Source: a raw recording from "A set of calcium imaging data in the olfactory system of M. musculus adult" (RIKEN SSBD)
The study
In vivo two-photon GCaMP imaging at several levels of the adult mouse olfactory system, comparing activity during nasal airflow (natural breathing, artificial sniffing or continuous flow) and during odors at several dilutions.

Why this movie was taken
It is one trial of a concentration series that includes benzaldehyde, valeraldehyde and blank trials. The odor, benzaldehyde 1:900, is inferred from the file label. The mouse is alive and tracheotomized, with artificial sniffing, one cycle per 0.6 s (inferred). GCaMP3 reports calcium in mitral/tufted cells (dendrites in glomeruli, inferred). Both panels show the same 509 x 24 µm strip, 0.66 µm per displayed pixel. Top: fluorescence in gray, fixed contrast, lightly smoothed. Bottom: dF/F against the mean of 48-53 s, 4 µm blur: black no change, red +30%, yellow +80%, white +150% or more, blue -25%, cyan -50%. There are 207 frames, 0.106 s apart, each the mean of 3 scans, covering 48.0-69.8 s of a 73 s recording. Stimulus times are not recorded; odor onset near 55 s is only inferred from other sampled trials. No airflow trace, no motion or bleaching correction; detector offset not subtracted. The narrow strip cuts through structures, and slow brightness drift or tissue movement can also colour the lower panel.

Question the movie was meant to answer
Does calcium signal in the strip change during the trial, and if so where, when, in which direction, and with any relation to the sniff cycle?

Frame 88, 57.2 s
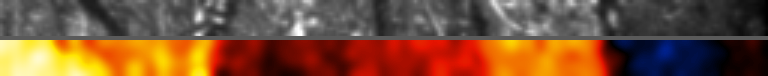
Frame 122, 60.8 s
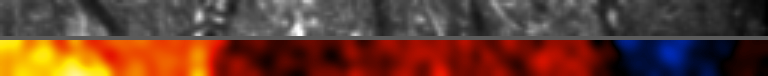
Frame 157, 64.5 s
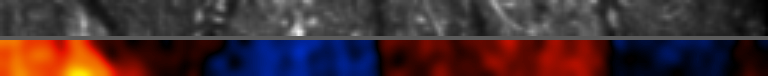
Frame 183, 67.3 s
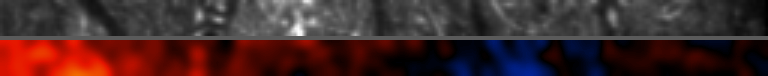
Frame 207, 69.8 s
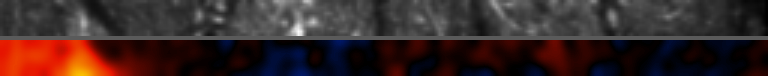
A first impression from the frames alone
A nearly silent site gains a sniff-period rhythm that outlasts the odor. Seen: before odor this tissue shows almost no cycle. After odor it swings by roughly 10-15% and is high when the brightest glomerulus is low (64.5 s), sharing the half-cycle of the boundary pair. Inference: if lingering odor is resampled at each sniff, rhythm and shelf should fade together. If cells are held depolarized, weak airflow input that was previously subthreshold is unmasked. Either would be a short-lived history effect on airflow coding.

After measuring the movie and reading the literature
Sniff-paced pulsing continues in one glomerulus after odor
In all four odor trials examined, from one mouse, a patch of olfactory bulb that barely followed the sniffs before odor kept a stronger sniff-paced calcium rhythm for seconds afterwards, near the timing of its odor response, which suits leftover odor better than a new sensitivity to airflow, though the cause was not tested.

No stimulus or airflow trace, pump stop or sensory-terminal recording exists for this trial, so the cause of the effect is untested. What can be counted is the rhythm: it is larger after odor than before in 4 of 4 odor trials and unchanged in the one blank, all from one strip in one mouse.

Each inhalation brings air, and any odor in it, to the nasal lining, so mitral/tufted dendrites can pulse at the sniff rate. In the far-left patch the swing rises from 2.7% of baseline before odor to 11.9% after, and from 2.7% to 8.8% of current fluorescence. Brightness alone therefore does not explain it. It exceeds off-frequency noise, and tissue shifts are about 0.05 um or less. The patch peaks when the brightest glomerulus dips, as claimed. If the boundary pair means the two bright spots at that glomerulus's edge, that claim is wrong: they pulse with the bright glomerulus.

Is it unmasked airflow input? In all four odor trials the post-odor phase lies far from the weak pre-odor phase, so the old rhythm is not simply enlarged. It overlaps the odor-period phase in two trials and is shifted from it in the other two, by about 26 and 48 degrees. The pre-odor rhythm may be spill from adjoining tissue, leaving the patch's own airflow phase unknown.

Do rhythm and shelf fade together? Across odor and recovery they correlate in all four odor trials, but that leans on the step between periods. Within recovery alone only the valeraldehyde trial shows it; the three benzaldehyde trials give no significant relation, and in two the shelf hardly falls before the recording ends. The rhythm also grows relative to the shelf in three of four trials, most in the valeraldehyde one. These results count against a plain tail of unchanged form.

I still favor odor left in the nose or tubing, resampled at each sniff, at about 60%: it explains the phase change, the blank, and the joint disappearance after valeraldehyde, and falling concentration could account for the lag and ratio. Raised excitability remains possible.

The nearest paper opened attributes small post-odor transients under artificial inhalation to incomplete odorant clearance (PMC6597857). A study of awake mice finds long post-odor activity of inverted sign (PMC13066794), unlike this tail. What may be new is only the within-glomerulus comparison of phase and rhythm across periods; the likely source paper could not be read. Clean-air flushing, or stopping the pump after odor, would decide.

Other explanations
1. Depolarized cells unmask weak airflow input (the reader's idea). For: gain after scaling in 4 of 4; rhythm/shelf ratio rises in 3 of 4; flat shelf and rhythm in 2 of 4. Against: phase is far from pre-odor phase in 4 of 4; Val2700 loses the rhythm with the shelf, though a depolarization account predicts that too. The pre-odor rhythm may be spill from adjoining tissue, so the site's own airflow phase is unknown and this rival is not excluded. About 15%.
2. Persistent network or intrinsic after-response. For: near-flat shelf in Bz900 and Bz300 to the end. Against: sniff locking as strong or stronger relative to the shelf. About 15%; may coexist with residual odor.
3. Scaling by brightness or detector offset. Against: percent of current fluorescence rises in 4 of 4 odor trials and phase flips. An unsubtracted detector offset remains, but it cannot flip phase. About 2%.
4. Motion or focus. Against: small shifts, absent in blank. For: left-strip x shifts at sniff rate grow from 0.013 to 0.053 px, probably driven by the brightness change. About 3%.
5. Airflow changed by valve switching. For: in the blank, the bright glomerulus drops from 17.1% to 8.1% during 55-61 s, so switching changes what the nose receives. Against: this site is unchanged in the blank. About 5%.

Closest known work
Nearest: PMC6597857 (opened by passages): two-photon M/T imaging with artificial inhalation in mouse. Says small transients right after odor 'likely reflect incomplete clearance of odorants from in front of, or inside, the nasal cavity', and reports mitral responses outlasting OSN input. Same leading explanation; differs in 0.25 Hz inhalation and single cells. Not found in the passages read, so possibly new: comparing post-odor sniff phase and rhythm/shelf ratio with the odor and pre-odor periods in one glomerulus.

PMC13066794 (opened by passages): M/T glomeruli in awake mice; long post-odor activity anticorrelated with the ON response. Here the tail keeps the ON sign.

PMC7378796 (opened by passages): baseline sniff locking and odor-evoked phase shift in putative mitral cells; not post-odor.

PMC3027679 (opened by passages): M/T respiratory rhythm from airflow alone; not after odor.

PMC3578271 (opened by passages): OFF responses in juxtaglomerular cells.

PMC3610170 (opened by passages): apparent offset responses from sniff bursts; sniff pacing here is inferred from the record, and the constant 1.67 Hz rhythm agrees.

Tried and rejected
Gray-level percentages alone: display black level inflates them, so dF/F was decoded from the lower panel. Registration first failed on a library argument and was rerun. Co-decay over 57-69 s looked strong but was not significant within the post-odor window in 3 of 4 odor trials, so 'rhythm and shelf fade together' was narrowed to Val2700. 'Same phase as odor' was narrowed to 2 of 4. A second left sub-region (x 65-85) also gained rhythm in Bz900, Bz300 and Bz2700, but not in Val2700, where its amplitude was 0.39 before and 0.24 after. All ten paper searches were used.

